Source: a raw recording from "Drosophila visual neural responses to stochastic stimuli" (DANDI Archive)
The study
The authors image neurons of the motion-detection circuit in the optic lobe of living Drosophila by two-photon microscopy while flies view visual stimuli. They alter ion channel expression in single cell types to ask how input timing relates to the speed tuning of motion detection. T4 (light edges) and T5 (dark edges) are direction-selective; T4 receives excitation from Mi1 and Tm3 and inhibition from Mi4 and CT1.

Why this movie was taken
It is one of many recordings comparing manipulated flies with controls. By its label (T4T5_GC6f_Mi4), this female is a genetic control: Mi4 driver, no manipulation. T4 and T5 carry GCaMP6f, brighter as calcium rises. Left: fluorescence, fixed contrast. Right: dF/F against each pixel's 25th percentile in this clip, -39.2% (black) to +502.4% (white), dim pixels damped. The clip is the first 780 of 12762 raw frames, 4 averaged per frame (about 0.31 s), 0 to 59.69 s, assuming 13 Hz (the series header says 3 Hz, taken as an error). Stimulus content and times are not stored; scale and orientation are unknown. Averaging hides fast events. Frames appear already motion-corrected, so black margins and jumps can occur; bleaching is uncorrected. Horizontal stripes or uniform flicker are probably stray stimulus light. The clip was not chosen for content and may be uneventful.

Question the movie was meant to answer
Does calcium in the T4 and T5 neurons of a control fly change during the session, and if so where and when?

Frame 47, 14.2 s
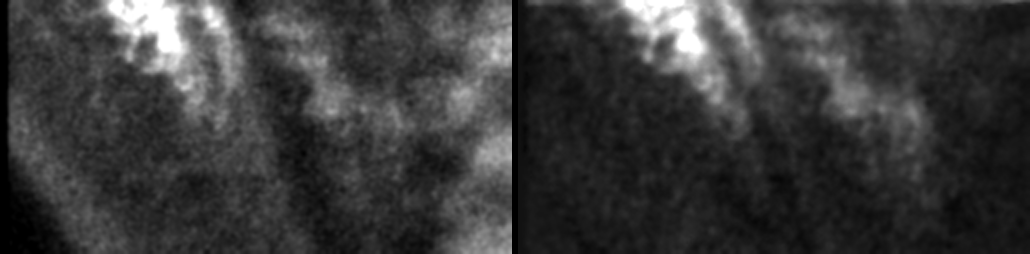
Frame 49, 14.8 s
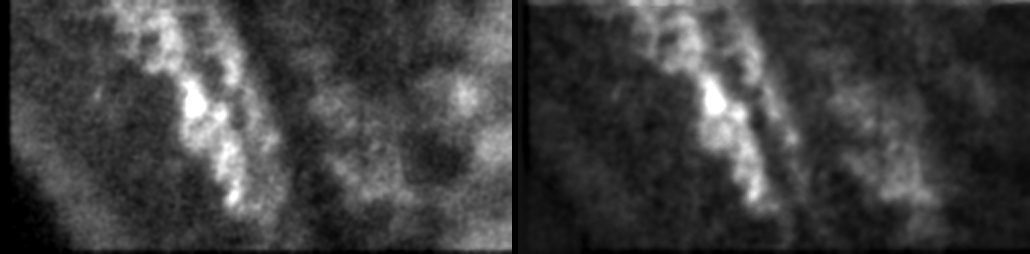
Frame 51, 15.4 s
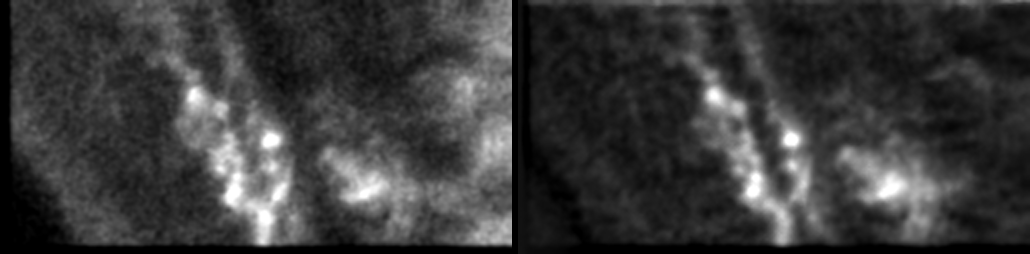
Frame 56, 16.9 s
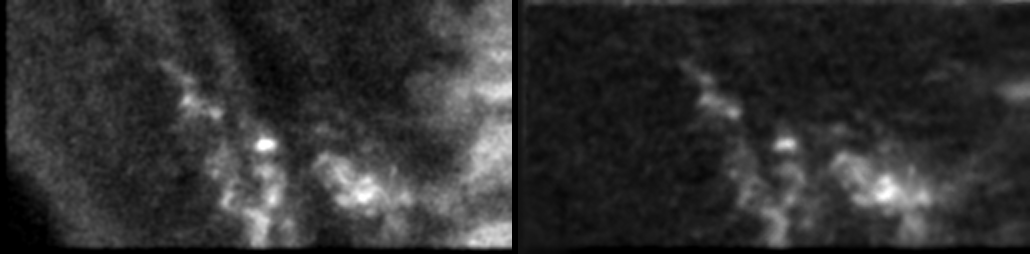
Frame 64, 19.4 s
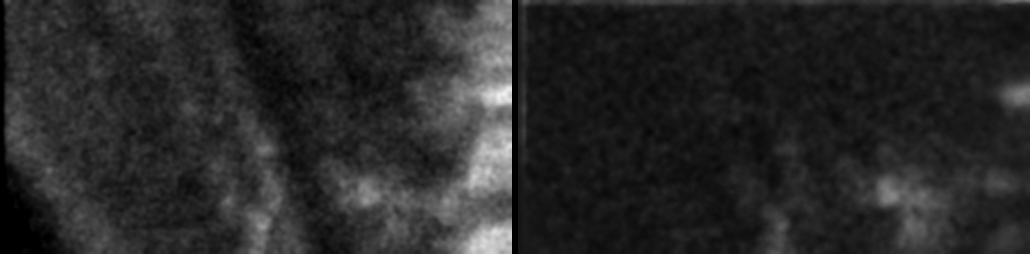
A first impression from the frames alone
Wave texture pairs with the presumed light or dark phase, not with direction. In waves 1 and 3 the active terminals form two clean beaded lines with a clear dark lane between them (14.8-15.4, 32.3-32.6 s). In waves 2 and 4 they form hazier patches, arches and forks, and the lane is partly lost (26.5-27.1, 44.3-45.5 s). Waves 1 and 2 share a direction, as do 3 and 4, so the texture follows the other pairing, which the notes assign tentatively to brightening and dimming. T4 and T5 terminals are known to share the same layers. If waves 1 and 3 are mostly T4 and waves 2 and 4 mostly T5, the two types may occupy different fine positions within a layer. Screen-light haze or focus change could also soften waves 2 and 4.

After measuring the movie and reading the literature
Light and dark edges light different nerve endings
In two of six fly recordings, waves of activity that probably follow brightening edges light nearly the same tiny spots whichever way they travel, and waves that probably follow darkening edges light a different set, as expected if light-edge cells (T4) and dark-edge cells (T5) have separate, intermingled endings.

What could not be tested comes first: there is no stimulus file, no T4-only or T5-only driver, no depth measurement, and one sweep of each kind in this clip. Three of five other movies do not repeat the effect.

T4 and T5 neurons send terminals to the same layers of the lobula plate; T4 answers moving light edges and T5 dark edges (established). The first reader saw that four calcium waves differ in texture, and that texture follows the presumed light or dark phase, not direction.

In this movie the pairing is real. Fine peak maps of waves 1 and 3, which travel in opposite directions, correlate at 0.74, and waves 2 and 4 at 0.67; the four other pairs give 0.28 to 0.38. It holds without my registration and at finer scales. In one quarter of the strip, however, waves 1 and 2 (0.64) match better than waves 2 and 4 (0.52). A light/dark index per pixel repeats between directions (r about 0.7; displaced maps at most 0.27). In the strip across the gap, only the dark pair matches.

The description is less secure. Graininess is not paired, and the dark lane is only modestly weaker in waves 2 and 4. What differs is which spots light up.

The polarity label is inferred. Stray screen light in four other flies rises, falls, rises and falls, and this movie's black corner follows it (r=0.74). Waves 1 and 2 come late in or after a rise and a fall, waves 3 and 4 near the start of one, as edges going one way and then back would give.

A focus shift is the main rival, since tissue moves most in waves 1 and 3. Static texture does not clearly pair, though that test has no known focus change to validate it. Within wave 1 the map survives a 5 px shift (0.68) while staying unlike waves 2 and 4 over the whole strip; in the upper half, late wave 1 matches wave 2 (0.55) almost as well as early wave 3 (0.58). Averaging and smoothing treat all waves alike.

One of five other movies repeats it fully (0.69, 0.64 v 0.05 to 0.15), one for the dark pair only, three not, one of these pairing more by direction. Generic windows may explain that, untested. The claim therefore covers 2 of 6 movies.

The simplest explanation is separate, intermingled T4 and T5 terminals (about 75%); no consistent sublayer appears. Published work already separates single T4 and T5 terminals by light or dark preference (PMC13211874). What is left is a cross-check between directions. The source paper could not be opened. I score it low.

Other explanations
1. Focus or tissue shift shared by w1 and w3: about 13%. For: frames shift most in those waves (up to 5 px), and horizontal shift at the top is larger in both (about 2-3 v 1 px). Against: static texture does not clearly pair (left edge: polarity pairs 0.86, 0.80, others 0.70-0.86, means 0.83 v 0.79; somata 0.89, 0.90 v 0.85-0.92); the map keeps 0.68 (0.75 in the upper half) between early and late w1 although the shift changed by about 5 px, while w1-w2 and w1-w4 stay at 0.22-0.38 over the whole strip; rec_15982346 repeats with shifts of at most 2 px. This static test has no known focus change to validate it.
2. Screen-light haze: about 3% for the pairing. Against: background subtracted, fine structure used, light level differs between w2 (dark) and w4 (bright), graininess not paired. It may still weaken the lane in w4.
3. One cell population, with spots set by onset time or adaptation: about 6%. Against: paired waves are about 58 frames apart and never adjacent. Not excluded without drivers.
4. Chance from the shared two-strip layout: about 3%. Against: r=0.71, 0.63 v 0.18-0.26 after removing the across-strip profile. For: most other movies show no pairing.

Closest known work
Nearest: PMC13211874 (opened). ROIs of single T4 and T5 axon terminals are extracted automatically by their 'unique contrast- and direction-selective responses to ON and OFF edges' moving in four directions, with a per-pixel contrast index (threshold 0.5). Same: terminals in the lobula plate are separated by light/dark preference. Differs: passages read do not correlate fine maps between opposite directions; that cross-check is all that is left as new, and it is methodological.
PMC5582866 (opened): T4 light and T5 dark selectivity, both types ending in four shared layers. Same biology; no paired texture maps in the passages read.
PMC4496578 (opened): review; T4 and T5 subtypes end in the same strata, up to four of each per column. Anatomy, no imaging maps.
PMC5047565 (opened): T4/T5 terminal response maps to gratings by direction. No light/dark edge comparison in the passages read.
PMC6361130, PMC6797552, PMC12488493, PMC12724164: seen in search only, not opened.

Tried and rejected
Graininess: not paired. Right-strip maps: w2-w4 match (raw 0.84) but w1-w3 only 0.39, no better than w1-w4 raw (0.40), so the light pair fails there. Strip centroid: differs between waves, not cleanly by polarity, so the strip was not assigned to medulla or lobula dendrites. Sublayer offset: inconsistent. Per-pixel direction index: r=0.61-0.67, within displaced null (max 0.62-0.75), mainly strip layout. Early/late sub-windows: non-overlapping parts of the sweep match poorly even within polarity (w1 late v w3 late 0.24-0.35; w3 early v late 0.43-0.44), so whole-sweep maps are needed. Processing: the clip is an averaged excerpt (4 raw frames, 8-bit, 1-px smoothing, stored frames already motion-corrected). Averaging and smoothing apply to all waves alike, so they could blur maps but not by polarity; residual motion or focus change could. I used the fluorescence panel, not the dF/F panel, and the first 780 of 12762 frames hold one sweep of each kind. Weak events such as the fork at frame 70 were not assigned a polarity.

